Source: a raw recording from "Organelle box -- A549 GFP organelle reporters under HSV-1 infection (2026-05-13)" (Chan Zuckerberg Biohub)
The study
Live A549 human lung adenocarcinoma cells, each well carrying one GFP-tagged organelle marker, are left uninfected or infected with mCherry-tagged herpes simplex virus 1 at MOI 3 and imaged on a spinning-disk confocal. The collection pairs organelle reporters with label-free phase, a DNA stain and the viral signal.

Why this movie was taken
It is one of 8 uninfected fields for this marker, for comparison with 15 infected fields (well B5). Top left: GFP-RPL36 (ribosome marker), maximum projection that may not span the cells' whole depth. Top right: phase reconstructed from brightfield, one plane. Bottom left: virus mCherry channel, one plane; no virus was added here. Bottom right: Hoechst (DNA), one plane. 0.352 µm per pixel. Eight frames, 3 h apart, 0 to 21 h, timed from virus addition to the infected wells. Cells can move, divide or detach unseen between frames. Fluorescence is reduced in size and shown at gamma 0.7 with fixed contrast; the brightest parts can saturate. Bleaching, drift and focus are not corrected. Fields of one well may overlap and are not independent replicates. The field was not chosen for what it shows and may be uneventful.

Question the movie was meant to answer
Without virus, how do the cells, their nuclei and the RPL36 signal look over 21 h, and what, if anything, changes?

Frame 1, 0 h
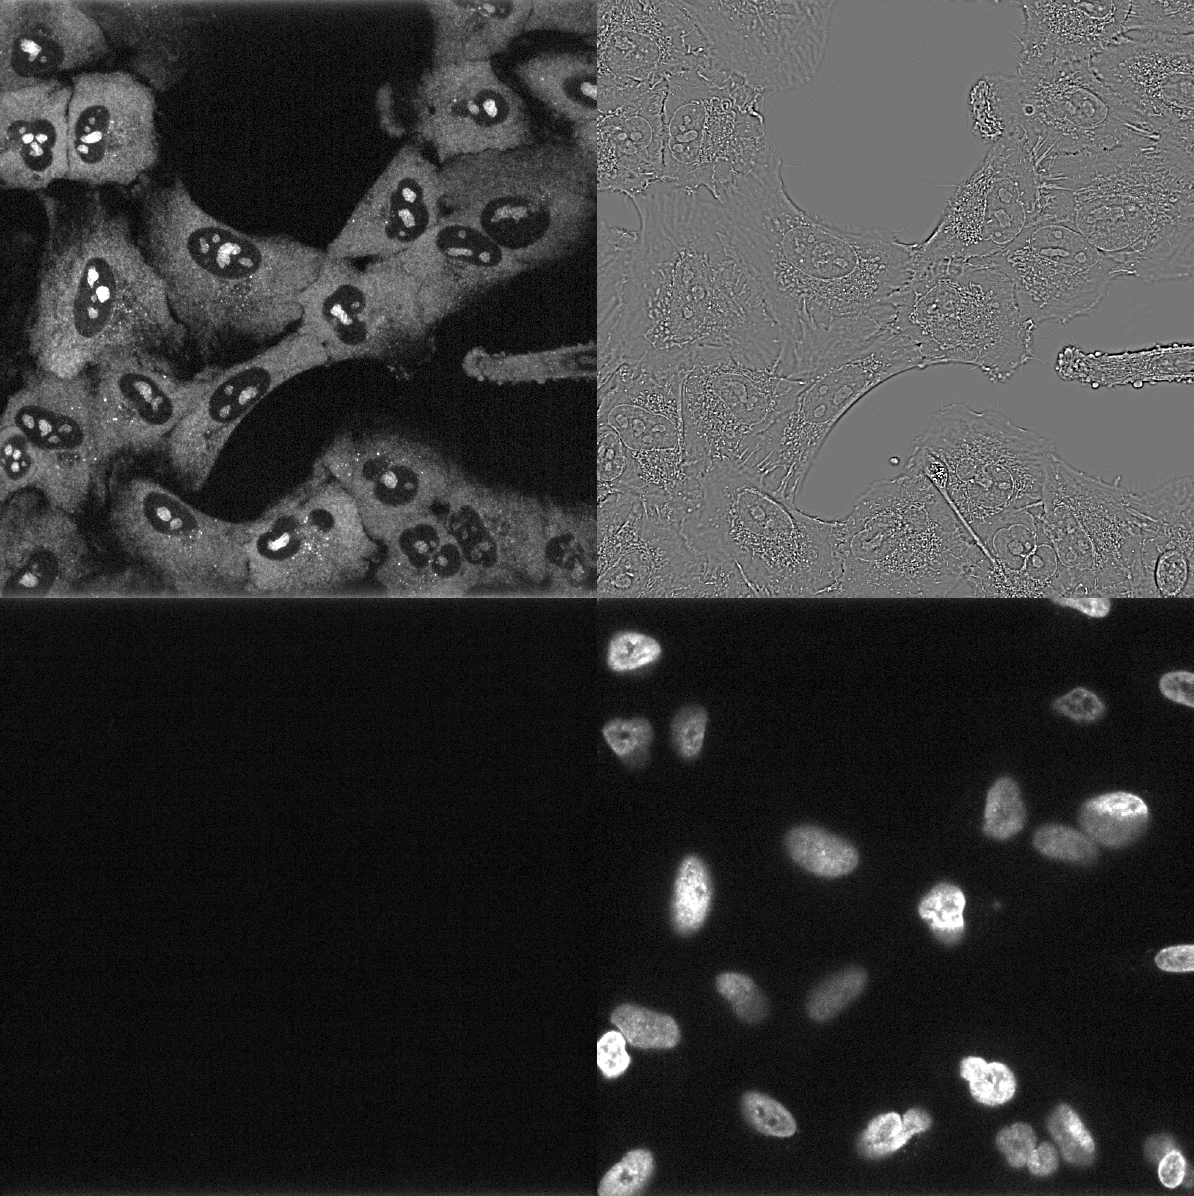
These A549 cells are running ordinary ribosome production, and GFP-RPL36 marks both ends of that line. RPL36 is a protein of the large (60S) subunit: from other work, it is made in the cytoplasm, imported into the nucleus, built onto new rRNA in the nucleoli, then exported to join the translating pool. The frame fits that cycle, with RPL36 concentrated in one to several nucleoli per nucleus, spread through the cytoplasm and scarce in the nucleoplasm, as expected if subunits pass through quickly. The reporter cannot by itself separate assembled ribosomes from free protein. Small bright cytoplasmic puncta are unexplained, perhaps lysosomes or protein aggregates.

HSV-1 takes over host translation and remodels the nucleus, so this well asks what the cells do unprompted. The mCherry channel is dark, as it should be without virus.

The cells are spread and attached, forming an incomplete sheet with open gaps they could migrate or divide into; one narrow, rough-edged cell or process projects into a gap. Most nuclei are smooth ovals, but several are lobed or clustered, pointing to pre-existing nuclear irregularity rather than infection. No clear mitotic figure is visible. Hoechst brightness differs between nuclei, but a single plane makes it a poor measure of DNA content.

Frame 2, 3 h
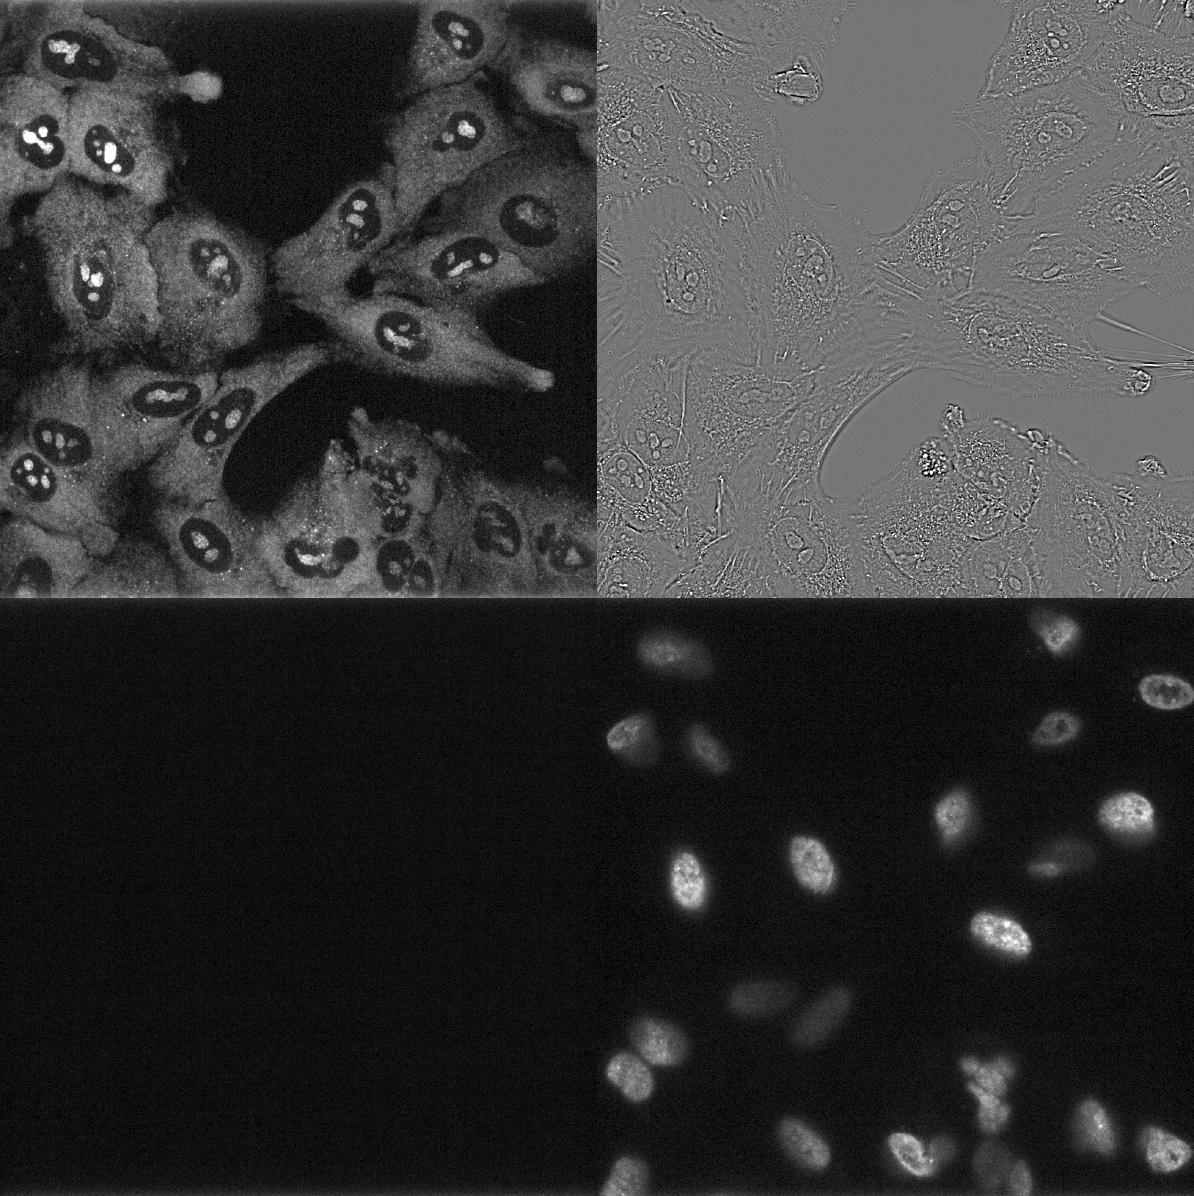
These uninfected cells are crawling and reshaping, and one has probably divided unseen. The cell at the centre has stretched into the lower gap, its nucleus going from indented to smooth oval and its new process ending in a RPL36-rich rounded tip. A cell at the upper left has pushed out a similar knobbed process. Either could be a protrusion or a trailing end, since a 3 h step hides the order. The narrow projection seen at 0 h is gone, having retracted or moved away.

The lobed nucleus beside the lower gap is replaced, in the same place, by two touching groups of small lobes, each holding small RPL36-rich nucleoli. That fits two daughters in early G1, with lobing from normal envelope reassembly or missegregation. The ruffled, blebby edge could be respreading. Its uncondensed Hoechst and its nucleoli argue against early death, though fragmentation without division is not excluded.

Elsewhere RPL36 still fills nucleoli and cytoplasm, arguing for continued ribosome assembly. One mid-left nucleus shows weaker nucleoli and a hazier nucleoplasm, perhaps from overlying cytoplasm. Dimmer Hoechst in several blurred nuclei fits a focal shift rather than DNA loss. The mCherry channel remains dark.

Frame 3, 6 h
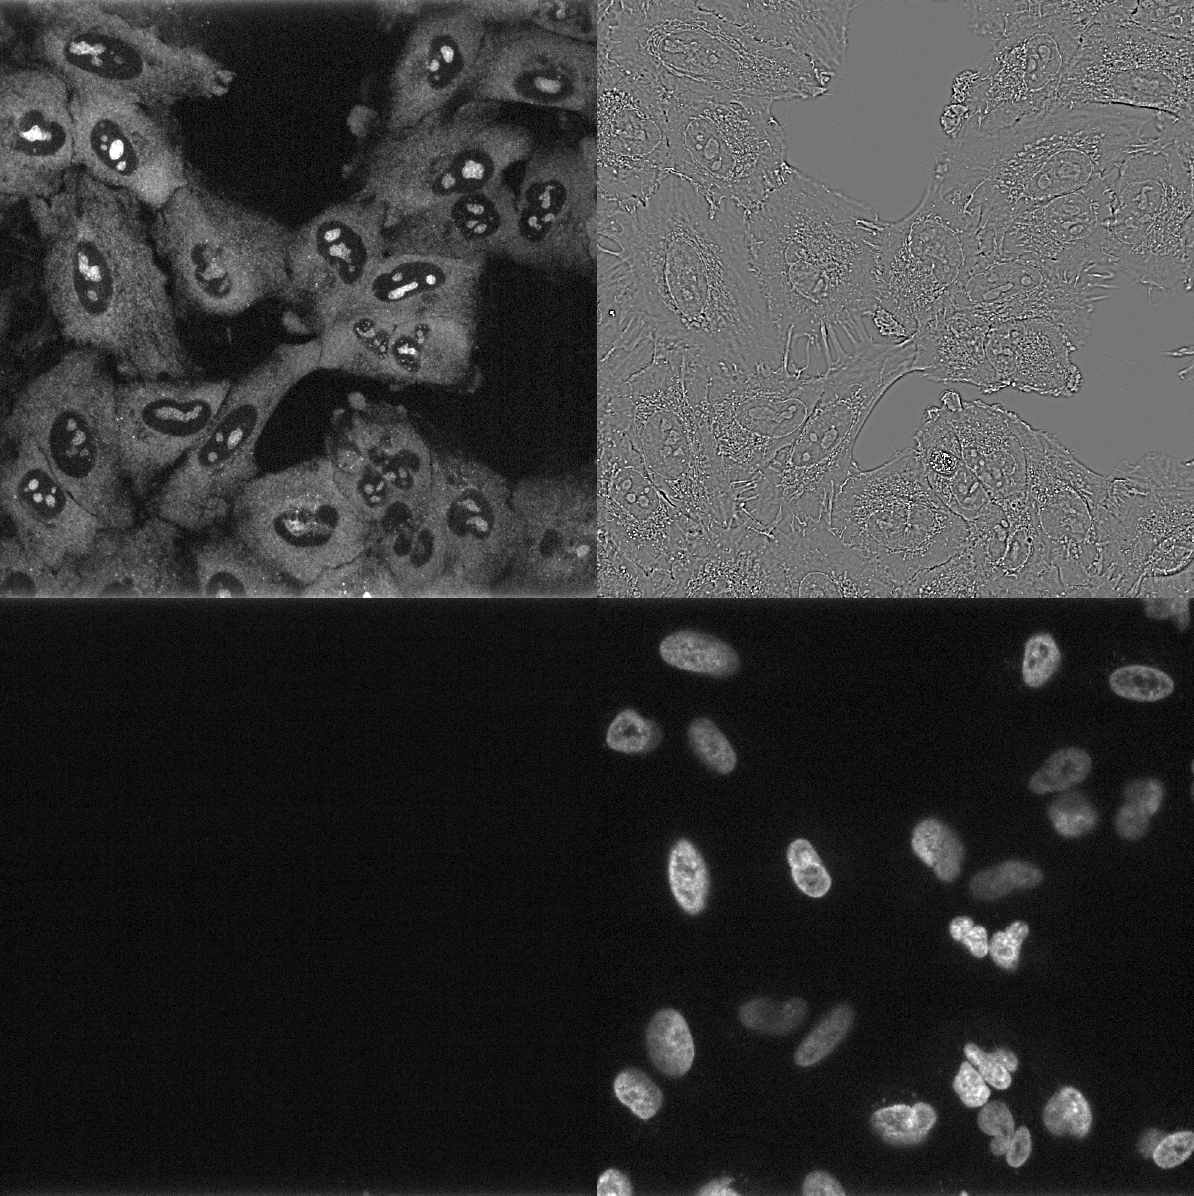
Two lobed, chromatin-bright nuclei now sit where the central cell's smooth oval nucleus was, so that cell probably went through an unseen mitosis. Its long knobbed process is gone and the cytoplasm is compact, as expected if it rounded up and respread. RPL36-positive nucleoli in both nuclei, many small in one and larger in the other, suggest ribosome assembly has restarted. Lobing can be normal as nuclear envelopes reform, but could also reflect missegregation. Whether these are separate daughters or one binucleate cell is unclear.

The two lobed groups beside the lower gap now resolve into adjacent nuclei with RPL36-positive nucleoli in attached cells, which strengthens the reading of a recent, perhaps abnormal, division. Just below them, an apparently persistent lobed nucleus or close pair has lost most of its nucleolar RPL36, though phase still shows nucleoli. The structures therefore remain while their reporter dims. At the upper right, two nuclei lie near where one bright nucleus was, possibly another division, though migration is not excluded.

The mid-left nucleus with weak nucleoli is now constricted into two lobes without virus; slightly better focus may sharpen this. Most other cells keep bright RPL36 nucleoli, and mCherry stays dark.

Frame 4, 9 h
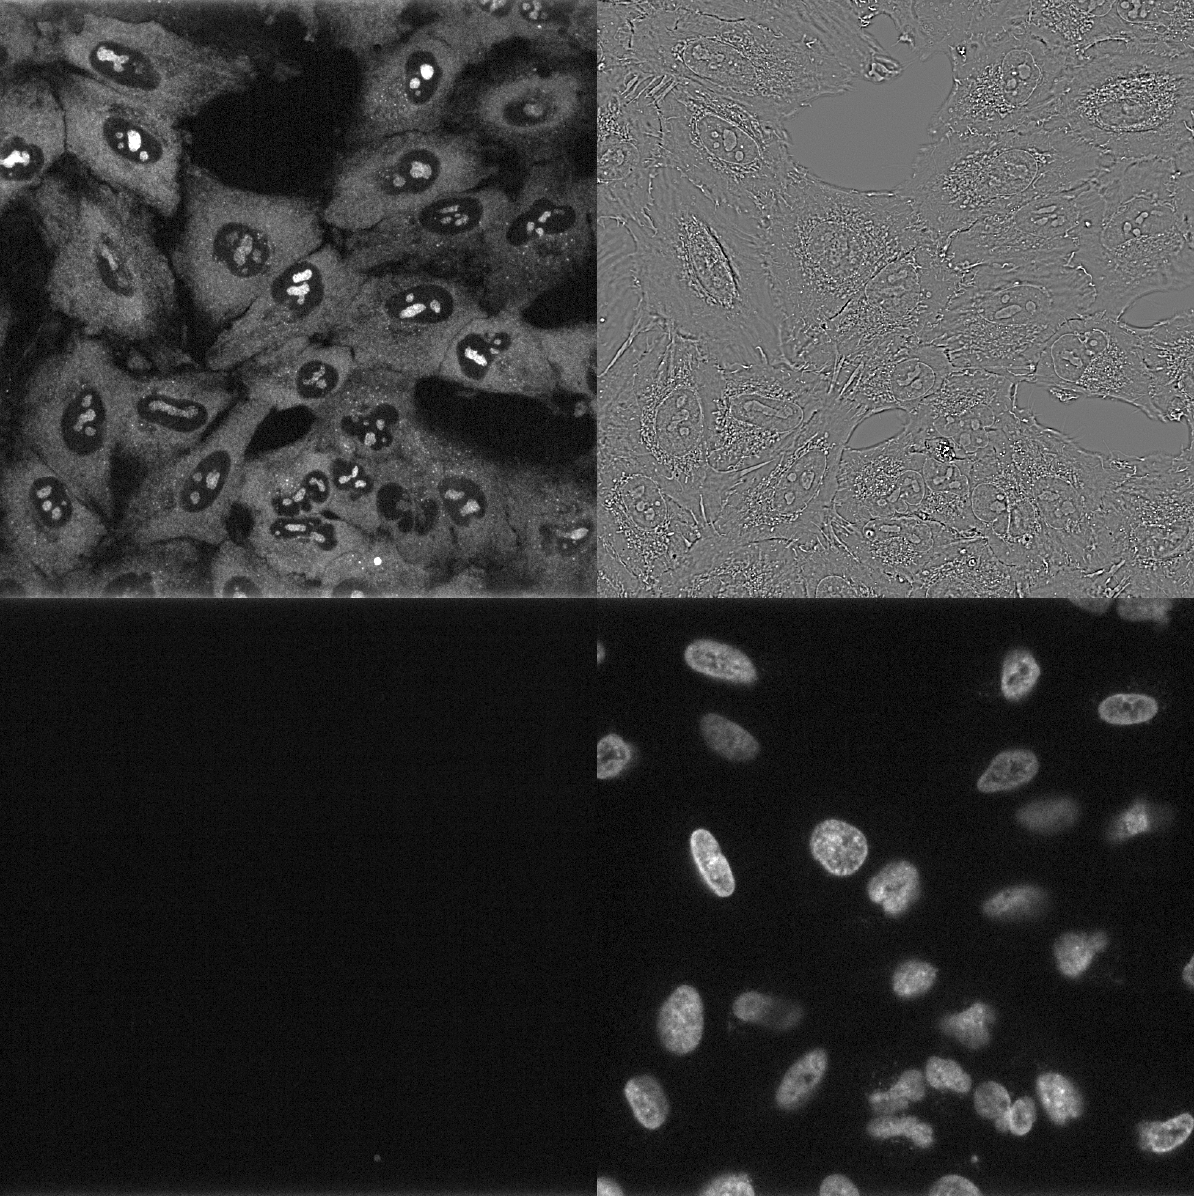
These uninfected cells are spreading into open space: neighbours now fill the space below the mid-left cells and narrow the larger gaps. The central pair of nuclei has probably separated into individual cells, favouring completed cytokinesis over one binucleate cell. One likely daughter keeps its nuclear bud, while a candidate sister is smoother and rounder; bright RPL36 nucleoli in both suggest ribosome assembly is re-established.

In the lower cluster, two elongated, irregular nuclei now lie where one lobed nucleus was, suggesting another unseen division, though crowding makes the lineage uncertain.

The constricted mid-left nucleus has apparently rounded out with clearer nucleoli, while its left neighbour has narrowed, with weak nucleoli and a hazy nucleoplasm. An upper-right nucleus also turned hazy. This appearance may therefore be reversible, probably reflecting cell thickening and overlying cytoplasm rather than lost ribosome production.

The faint mCherry speck near the bottom coincides with RPL36-channel and Hoechst spots, so autofluorescent debris is likelier than infection.

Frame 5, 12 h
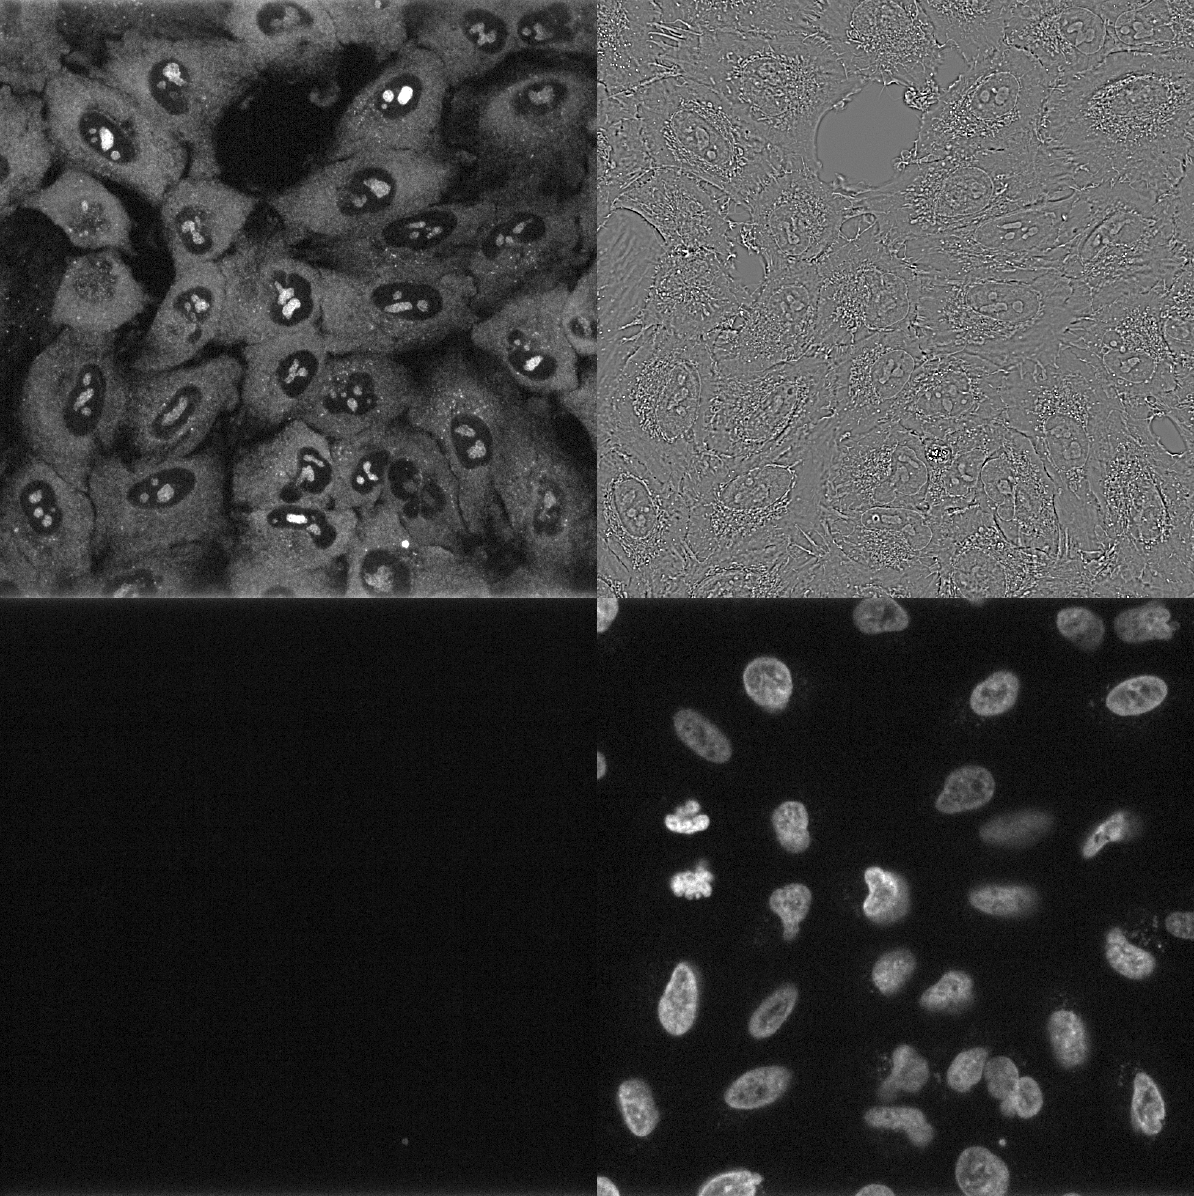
Two neighbouring mid-left cells have probably divided within these 3 h, one caught near the end of mitosis. Where the narrow, chromatin-bright nucleus lay at 9 h, two compact, lobed, strongly Hoechst-bright chromatin masses now occupy facing small cells, fitting telophase or very early G1. RPL36 no longer outlines a dark nucleoplasm there and shows only faint nucleolar spots, as expected when mitosis opens the nucleus and disperses nucleoli; overlying cytoplasm in these rounded cells may add to the haze. Their pairing and intact cytoplasm argue against apoptosis.

The large round nucleus beside them appears to have given two smaller, irregular ones, one with a tail, and both already hold RPL36-rich nucleoli. That pair is probably further along in nucleolar rebuilding. The narrow cell's haze at 9 h need not have been preparation for division: in chicken cells the nuclear barrier weakens only minutes before the envelope breaks down [PMC8823707], and the upper-right nucleus, still hazy, has not divided. Cell thickening remains a good explanation.

Cells have filled the right-hand gap except for a small hole, while rounding has opened space around the new pair. The mCherry speck still moves with its debris.

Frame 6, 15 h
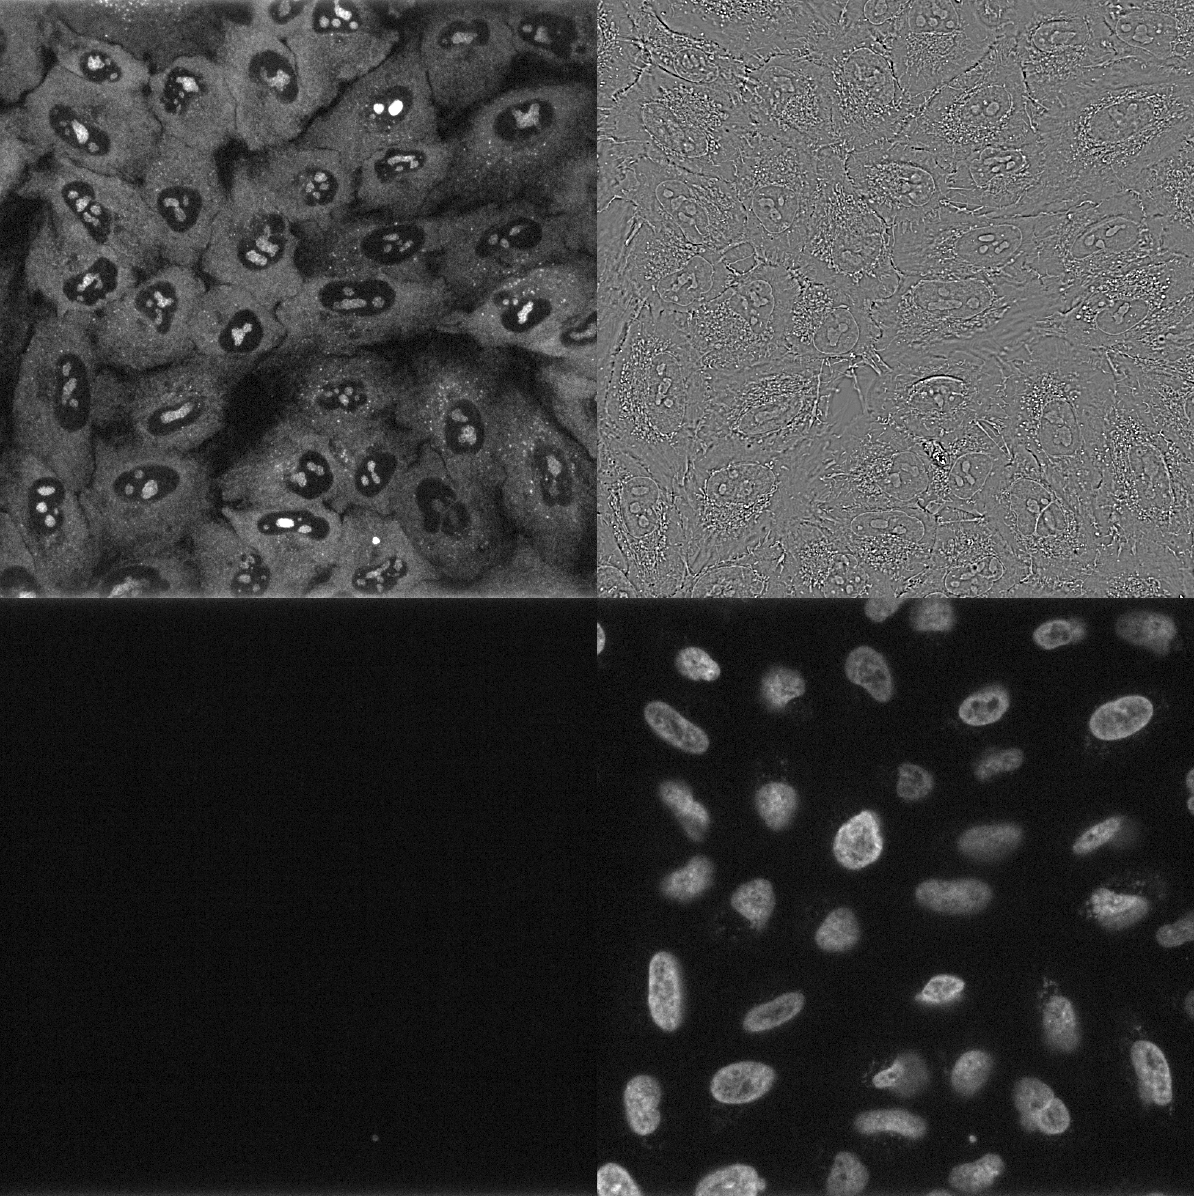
The mid-left pair has left mitosis and resumed interphase organisation, which confirms the telophase/early G1 reading at 12 h. Both daughters have respread, their chromatin has decondensed into dimmer, still irregular nuclei, and RPL36 again fills several bright nucleoli inside a dark nucleoplasm. Nuclear import and nucleolar rebuilding therefore became visible within 3 h, although RPL36 alone cannot show the rate of new ribosome production.

Two more cells probably divided unseen. Below the upper gap, two smaller nuclei with RPL36-rich nucleoli flank the former site of one large nucleus. At the bottom, a large nucleus with one merged nucleolus is replaced by a smaller, irregular one with many RPL36 foci, and a similar nucleus to its left is the likely sister. An upper-left pair may be a further division, but migration could also explain it. The hazy upper-right nucleus has cleared without dividing.

Cells have moved into the large upper gap and closed it, so division and migration are both making the sheet more continuous. The movement also opens space: near the centre, a cell has apparently moved up and left, leaving a new gap crossed by thin strands, probably retraction fibres. No viral mCherry signal appears; the speck still tracks debris.

